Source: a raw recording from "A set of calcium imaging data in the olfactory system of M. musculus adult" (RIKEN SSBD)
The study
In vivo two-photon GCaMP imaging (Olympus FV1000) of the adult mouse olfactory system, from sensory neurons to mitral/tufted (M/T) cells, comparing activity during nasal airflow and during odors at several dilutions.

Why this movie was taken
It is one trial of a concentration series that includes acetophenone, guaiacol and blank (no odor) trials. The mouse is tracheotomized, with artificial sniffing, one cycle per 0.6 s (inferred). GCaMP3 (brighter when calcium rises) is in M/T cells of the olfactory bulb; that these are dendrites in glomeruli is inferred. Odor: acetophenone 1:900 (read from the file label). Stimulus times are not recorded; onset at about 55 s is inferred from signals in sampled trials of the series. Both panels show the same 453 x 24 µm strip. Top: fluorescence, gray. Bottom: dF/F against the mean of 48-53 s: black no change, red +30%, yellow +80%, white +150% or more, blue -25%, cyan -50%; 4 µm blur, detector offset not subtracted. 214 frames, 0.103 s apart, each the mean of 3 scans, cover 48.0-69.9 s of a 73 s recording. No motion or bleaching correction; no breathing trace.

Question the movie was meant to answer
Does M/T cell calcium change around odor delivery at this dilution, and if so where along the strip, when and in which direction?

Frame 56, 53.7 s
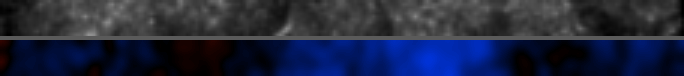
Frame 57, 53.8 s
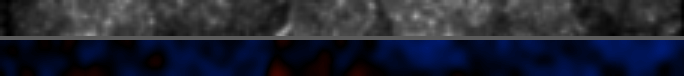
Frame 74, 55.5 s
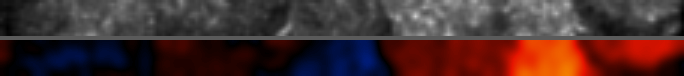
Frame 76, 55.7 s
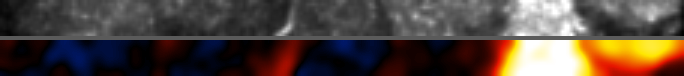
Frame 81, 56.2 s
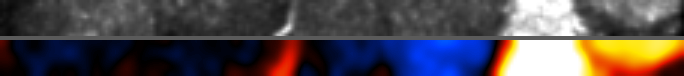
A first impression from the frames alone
A glomerulus excited in the blank trial is briefly raised, then suppressed, within about 0.5 s under acetophenone. Seen in frames: this domain is raised about 13% at 55.5 s, near its mean at 55.7 s and about 20% low at 56.2 s, while its neighbour reaches the top of the scale. The notes report that the blank trial excites the same domain from 55.4 s. Inference: the brief rise may be the start of the delivery-evoked response, which odor then cancels and reverses. M/T cells here would be combining a pressure or residual-odor input with an odor-specific suppressive one. The 13% rise is within the pre-odor range, so it could also be an ordinary sniff peak. Lateral inhibition from the neighbour, antagonism at the receptor and reduced glutamate release all remain possible.

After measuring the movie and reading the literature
Brief excitation precedes odor shut-off in one glomerulus
In both acetophenone trials opened, one patch of the mouse olfactory bulb brightens for about 0.2 s out of step with the sniff rhythm, then goes dark and stops following the sniffs; the single no-odor trial also starts with a brightening there, but without the shut-off.

What could not be tested comes first. There is one blank, one mouse and no valve, airflow or sensory-axon record, so the cause of the rise and of the suppression is open. One test was unfavourable: in the acetophenone trials an early sniff peak describes the rise as well as an added excitation, or better.

Mitral and tufted cells receive a rhythmic, air-driven input even without odor. Domain D, next to the strongest acetophenone responder, follows the artificial sniff at 0.600 s (model R2 0.92). The first reader saw D rise, then fall, at acetophenone onset, and feared that the rise was one more sniff peak.

It is ordinary in height (+21%, pre-odor maximum +23%) but wrong in time. It comes at 55.51 s, between peaks predicted for 55.11 and 55.71 s, where 13 phase-matched pre-odor frames ranged from -28 to +2%. Its two-frame excess over the sniff model is 22.7%; 145 overlapping fake onsets gave at most 10.7%. It survives four sub-regions and two offset assumptions, is even across D, and precedes the bright neighbour by one frame, so it is not stray light.

Rise then suppression at odor onset occurs in 2 of 2 acetophenone trials and 0 of 3 others. In both, sniff modulation of D drops from about 0.19 to 0.01. A delivery-time rise in D is clear in 3 of the 4 other movies, including the blank, and marginal in guaiacol 1:8100. In the blank, D alone responds clearly, and the domains that guaiacol and acetophenone drive best stay quiet, which disfavours carry-over.

The reader's first inference, a delivery-time response, is supported (0.93). The second, that acetophenone cancels the event seen in the blank, is my leading reading at only 0.45. A biphasic acetophenone response (0.25) and a phase-advanced sniff response (0.2) remain. Suppression of D is not unique to acetophenone: after guaiacol 1:2700 ends, D goes from +91 to -44%. Nor is the fall unusually fast; ordinary sniff declines are as steep.

Averaging, blur and the excerpt could not produce the rise, though offset and clipping change its size: 12% of D's pixels clip in the blank, so its +60% is a lower bound, and none clip under acetophenone.

The nearest paper opened, PMC8059884, already reports biphasic (26 of 748) and suppressed (54 of 748) pairs and links M/T suppression to reduced glutamate. What remains is one glomerulus whose onset rise coincides with a rise in a blank. The likely source, Iwata et al. 2017, was not readable and may plot these traces. A modest case of a known kind.

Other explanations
1. Acetophenone itself evokes a brief excitation of D, then inhibition (an intrinsic biphasic response). For: 2 of 2 acetophenone trials; biphasic glomeruli are published. Against: D also rises in the blank, and leads N by one frame. Not excluded, 0.25.

2. Odor advances D's sniff response before silencing it. For: height equals a sniff peak; a shifted template ties in Acp 1:900 and wins in Acp 1:100; R peaks about 0.12 s earlier in Acp 1:900. Against: in blank and Gua 1:2700 the best shift is 0 and an added pedestal fits better (0.221 against 0.435; 0.039 against 0.334), at unchanged phase. Not excluded, 0.2.

3. Ordinary sniff peak. Against: wrong phase, outside 145 fake onsets, repeated in Acp 1:100. 0.04.

4. Bleed from N. Against: flat profile, D leads N, D falls beside bright N. 0.02.

5. Movement, focus or other artefact. Against: domain-specific signs, recurrence. 0.04.

Suppression mechanism: receptor inhibition or antagonism, lateral inhibition from N/R, or presynaptic inhibition. Loss of sniff modulation fits lost input, but strong inhibition of the M/T cells would look the same. Untested.

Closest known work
Nearest opened: PMC8059884 (passages). Same: M/T glomerular imaging, double-tracheotomized mice, suppressive and biphasic glomeruli; in glutamate imaging 26 of 748 pairs (3.5%) were biphasic and 54 of 748 (7.2%) purely suppressed; M/T calcium suppression nearly always came with less glutamate. Left as new: only that the onset rise shares its time with a rise in a blank trial; I did not find that in the passages read.

PMC13116878 (opened, passages): basal glomerular activity is partly airflow-driven and leaves room for 'inhibited' glomeruli. Differs: slow basal maps, not onset dynamics.

PMC6597857 (opened, passages): artificial inhalation; some superficial tufted cells respond to clean air; suppression scarce. Differs: no two-part onset.

PMC7335155 (opened, passages): odor-odor antagonism in sensory neurons, a possible mechanism. Differs: not odor against a delivery response.

PMC7378796 (opened, passages): sniff-locking; flow matched to minimise the tactile component of delivery. Differs: no such onset event.

Iwata 2017 and Inagaki 2020: not available here, not read.

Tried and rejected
- Amplitude alone: does not separate the rise from sniff peaks; phase-matched, model and fake-onset tests do.
- Added rise against phase advance: undecided in acetophenone, added rise favoured in blank and Gua 1:2700.
- 'Recurs in every movie': narrowed; Gua 1:8100 is marginal (11.9% against a fake-onset maximum of 10.7%).
- 'Acetophenone-specific suppression of D': narrowed to odor onset. At Gua 1:2700 offset D goes from +91 to -44%; at Gua 1:8100 offset from +57 to -38%, with sniff modulation kept; blank troughs reach -36% after 62 s.
- 'Rapid' suppression: rejected. Steepest three-frame fall -0.34 and -0.40, against -0.41 and -0.46 in ordinary pre-odor sniffs. The drive may have stopped by about 55.6 s, the rest being indicator decay (inference).
- Ventilator reset: disfavoured, as ML has nearly the same phase before and late after onset (0.07 to 0.06-0.08), but its modulation is too small (0.017) to judge at 56.5-59.3 s.
- Bleed from N: rejected. Carry-over in blank: disfavoured.
- Processing: each frame averages 3 scans, so a one-frame lead is at the resolution limit; the baseline window and uncorrected offset rescale percentages but do not create the rise (two offsets tried). The excerpt omits 0-48 s. The 4 µm blur cannot make a rise flat across D. No bleaching correction: slow, cannot make a 0.2 s rise, but may add to the late decline.
- An unlisted trial could not be opened. Searches for a blank or airflow onset response truncated by odor found none.

